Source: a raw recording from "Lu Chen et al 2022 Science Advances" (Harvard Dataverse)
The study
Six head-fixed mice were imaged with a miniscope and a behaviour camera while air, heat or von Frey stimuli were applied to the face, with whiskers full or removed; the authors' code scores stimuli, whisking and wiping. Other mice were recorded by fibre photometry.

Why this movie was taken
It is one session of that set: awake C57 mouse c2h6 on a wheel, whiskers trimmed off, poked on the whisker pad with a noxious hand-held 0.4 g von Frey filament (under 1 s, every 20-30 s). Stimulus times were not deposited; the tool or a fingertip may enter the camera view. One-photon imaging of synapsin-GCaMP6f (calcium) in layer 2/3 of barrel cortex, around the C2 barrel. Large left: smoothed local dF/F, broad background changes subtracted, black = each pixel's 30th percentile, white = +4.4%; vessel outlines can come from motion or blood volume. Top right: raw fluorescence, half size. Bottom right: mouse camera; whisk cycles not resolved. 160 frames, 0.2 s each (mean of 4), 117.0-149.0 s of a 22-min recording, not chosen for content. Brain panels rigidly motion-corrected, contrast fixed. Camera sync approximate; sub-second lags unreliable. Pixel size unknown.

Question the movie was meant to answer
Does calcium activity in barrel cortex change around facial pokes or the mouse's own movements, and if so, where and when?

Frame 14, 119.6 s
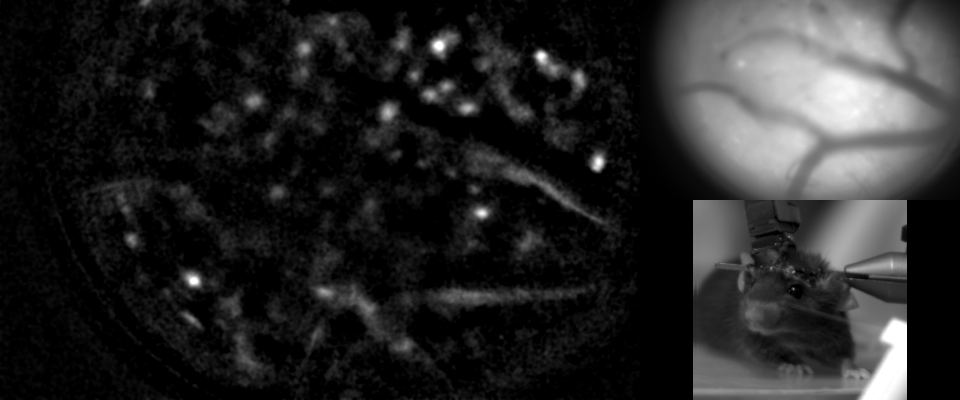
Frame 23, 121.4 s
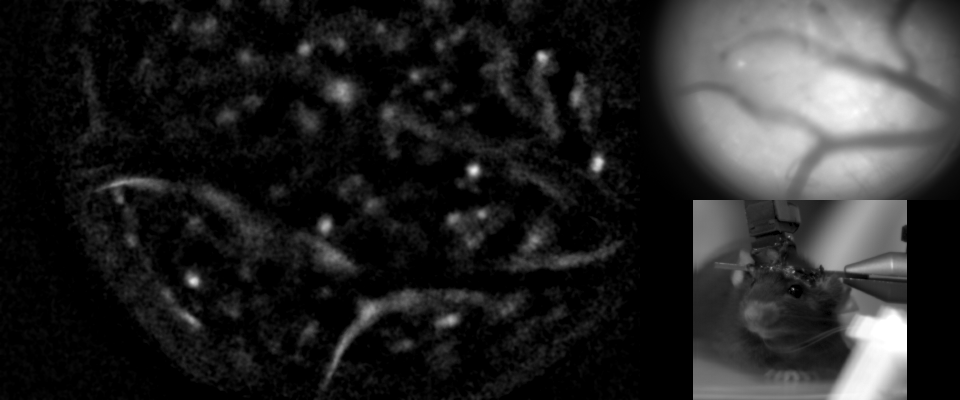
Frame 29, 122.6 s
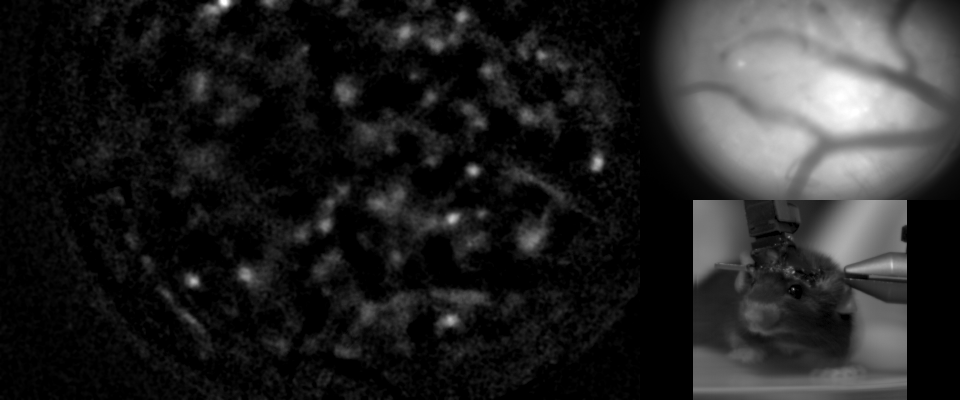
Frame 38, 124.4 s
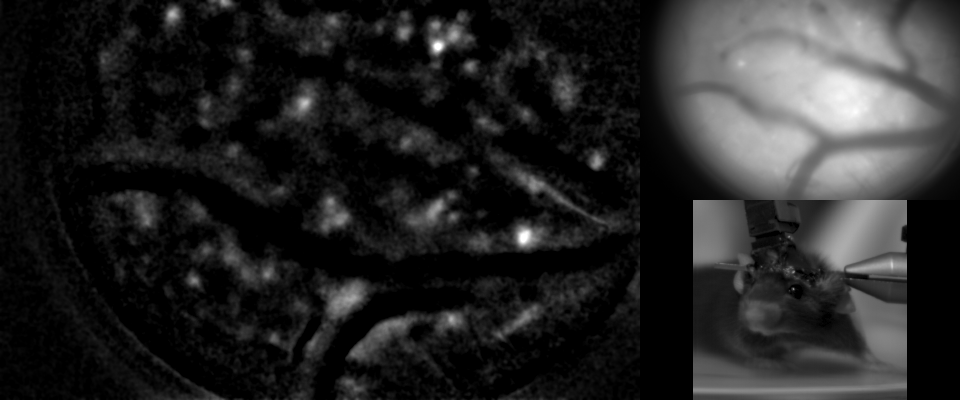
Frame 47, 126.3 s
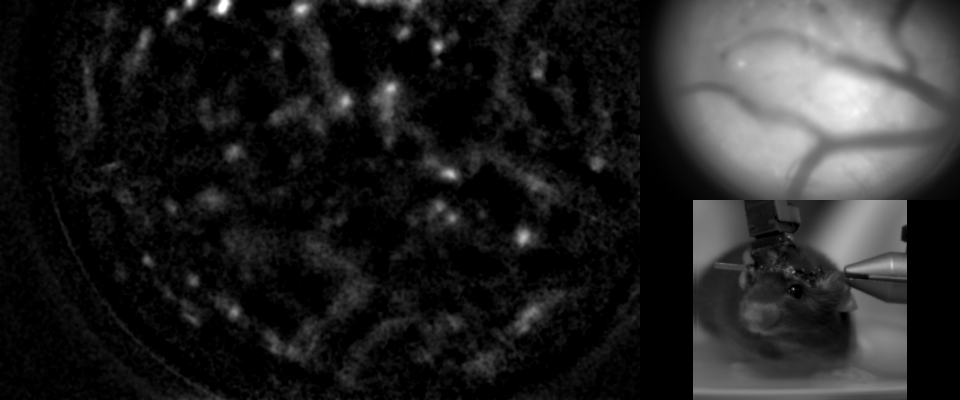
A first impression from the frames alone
The same few cells return in separate bouts, including a partial ensemble seen about 26 s earlier. Frames: the notes describe turnover, but several 'new' cells lie at positions used before. A cell just below the upper vessel has bouts near 132.5, 136 and 144-146 s. A cell low between the vessels is active at 117.8-122 s and again at 145-148 s. A site beside the upper vessel is active near 119-121, 132.5 and 144-147 s. Two of these, with a site beyond the upper vessel, are on in both 118.8-119.6 s and 144.4-146.2 s. Inference: firing may recur in a limited pool or repeating ensemble rather than pass to fresh cells, perhaps with posture or behavioural state. Position matches come from contact sheets, so close neighbours could be confused.

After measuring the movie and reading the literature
Cells re-fire, but no repeating group found
In half a minute of mouse touch-cortex activity, 53 of 128 bright spots lit up more than once, but several of the claimed "same cells" are neighbours, and the two moments said to share a group have only 2 of 128 spots in common, about what chance gives.

What cannot be settled comes first: CNMF-E over the full 22-min session was not possible, so small or rare ensembles remain untested. At the two claimed times a planted group of five cells is detected in 93-98% of runs, but three cells in only 54-59% and two in 27-35%.

Individual cells do return. Of 128 compact sources, 53 have two or more bouts in 32 s. The cell at (169,207) is active near 126, 132.6 and 145 s, and (266,274) has four bouts. Registration is good to about a pixel. 4-frame averaging, smoothing and the clipped floor can merge neighbours or hide weak activity, but cannot shift a source by 50 px.

The named matches are mostly wrong. The 136 s bout belongs to (203,248), about 53 px from the cell that fires at 132.6 and 145 s. The low cell of 117-128 s, (193,281), rises only weakly near 144.8 s, while the bright late cells lie 52-73 px away. Beside the upper vessel, 0 of 9 sites recur in all three windows.

The claimed partial ensemble shares 2 of 128 sources (1.4 expected, p=0.43), or 3 of 169 with looser detection (1.9 expected, p=0.29). None lies in the wedge between the vessels.

Some results go the other way. One window pair shares 5 sites (p=0.012, lowest of 253). Mean-square pattern correlation at 8-24 s exceeds shuffle (p=0.009), mostly from negative correlation (p=0.003), with a borderline positive part (p=0.062). Active-set overlap is 0.68 against 0.75 in shuffles, but that test finds a planted group of five only 33% of the time. Across the five other movies, overlap exceeds shuffle in 0, yet positive similarity does in 3. In c2h4 with intact whiskers, 4 of 93 sources are shared between the two pokes (1.4 expected, p=0.033), with vessel shadows and a brightness jump present. Recurrence in those movies is therefore open.

In this movie, two pokes share no source during or just after contact, with only 0.7-0.9 expected, which is too few to prove absence. Camera posture does not track pattern similarity (rho=-0.018, p=0.57).

Recurring cortical ensembles are known from longer recordings (PMC8376248), and whisker cortex has a sparse, ensemble-biased superficial population (PMC9485231). The source paper could not be found to read. My reading, limited to this clip, is ordinary re-firing by individual cells partly confused by eye; cause and spiking are untested.

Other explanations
Repeating group of 5 or more strongly active cells at the two claimed times: about 3%; power 93-98% and not seen.

Weak or 2-3 cell group, e.g. (438,46), (481,213), (388,110): about 12%; power is 27-35% for 2 cells and 54-59% for 3, so not excluded.

Recurrence at other times or lags: about 5%; positive similarity p=0.062 and weak global power.

Poke-locked recurrence: not supported for these two pokes. Tool in view about 119-121.4 and 140.2-141.6 s. Sites shared at threshold 40: 0 during both (0.9 expected) and 0 just after both (0.7 expected). These counts are too low to show absence. The claimed epochs are not at the same poke phase.

Posture: camera similarity v population similarity rho=-0.018, null -0.22 to 0.20, p=0.57; claimed epochs are at the 33rd percentile of camera distance, not unusually alike. Coarse and tool side masked; whisking not resolved.

Motion or vessel edges: not the source of the named cells. Likely contributes to pattern similarity at both pokes in c2h4_full, with vessel shadows and raw brightness +6.5 then -2.4%; yet there 4 of 93 sources are shared v 1.4 expected (p=0.033), so neuronal recurrence is not excluded in that movie.

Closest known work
Nearest opened: PMC8376248 (by keyword). Same: layer 2/3 calcium imaging in awake mice, ensemble overlap compared with shuffles. Differs: two-photon, visual cortex, 5-min sessions over weeks, and ensembles exceed shuffle. 

PMC9485231 (opened by keyword): whisker S1, touch response concentrated in about 1% of superficial excitatory cells that join ensembles disproportionately; differs in task and two-photon method.

PMC7043026 (abstract only): ensemble detection in barrel cortex. PMC6370338 (abstract only): sparse layer 2/3 firing in S1.

Left as new: nothing established; only the untested 2-3 cell group.

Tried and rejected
A check shuffle p values near 1 are not used: circular wrap inflated the null at long lags; redone at lags 8-24 s. The strict detector missed (388,110), so a looser one was run, same verdict. First-half/second-half overlap (39 v 51.7 expected) is biased low by selecting active cells and not used. My first draft understated the correlation excess: mean-square is above shuffle at p<0.05 in 5 of 6 movies (not c2h2_no); splitting by sign in a check shows the negative part exceeds shuffle in 5 of 6 and the positive part in 3 of 6.

Projection, averaging, excerpting: 4-frame averaging and smoothing can merge neighbours and blur onsets; the 30th-percentile black floor hides low activity, and local subtraction removes shared changes and can make halos or negative correlations. These could lower apparent overlap or produce anti-correlation, but cannot move one source 50 px. The 32 s excerpt could hide recurrence on longer times and holds only two pokes.

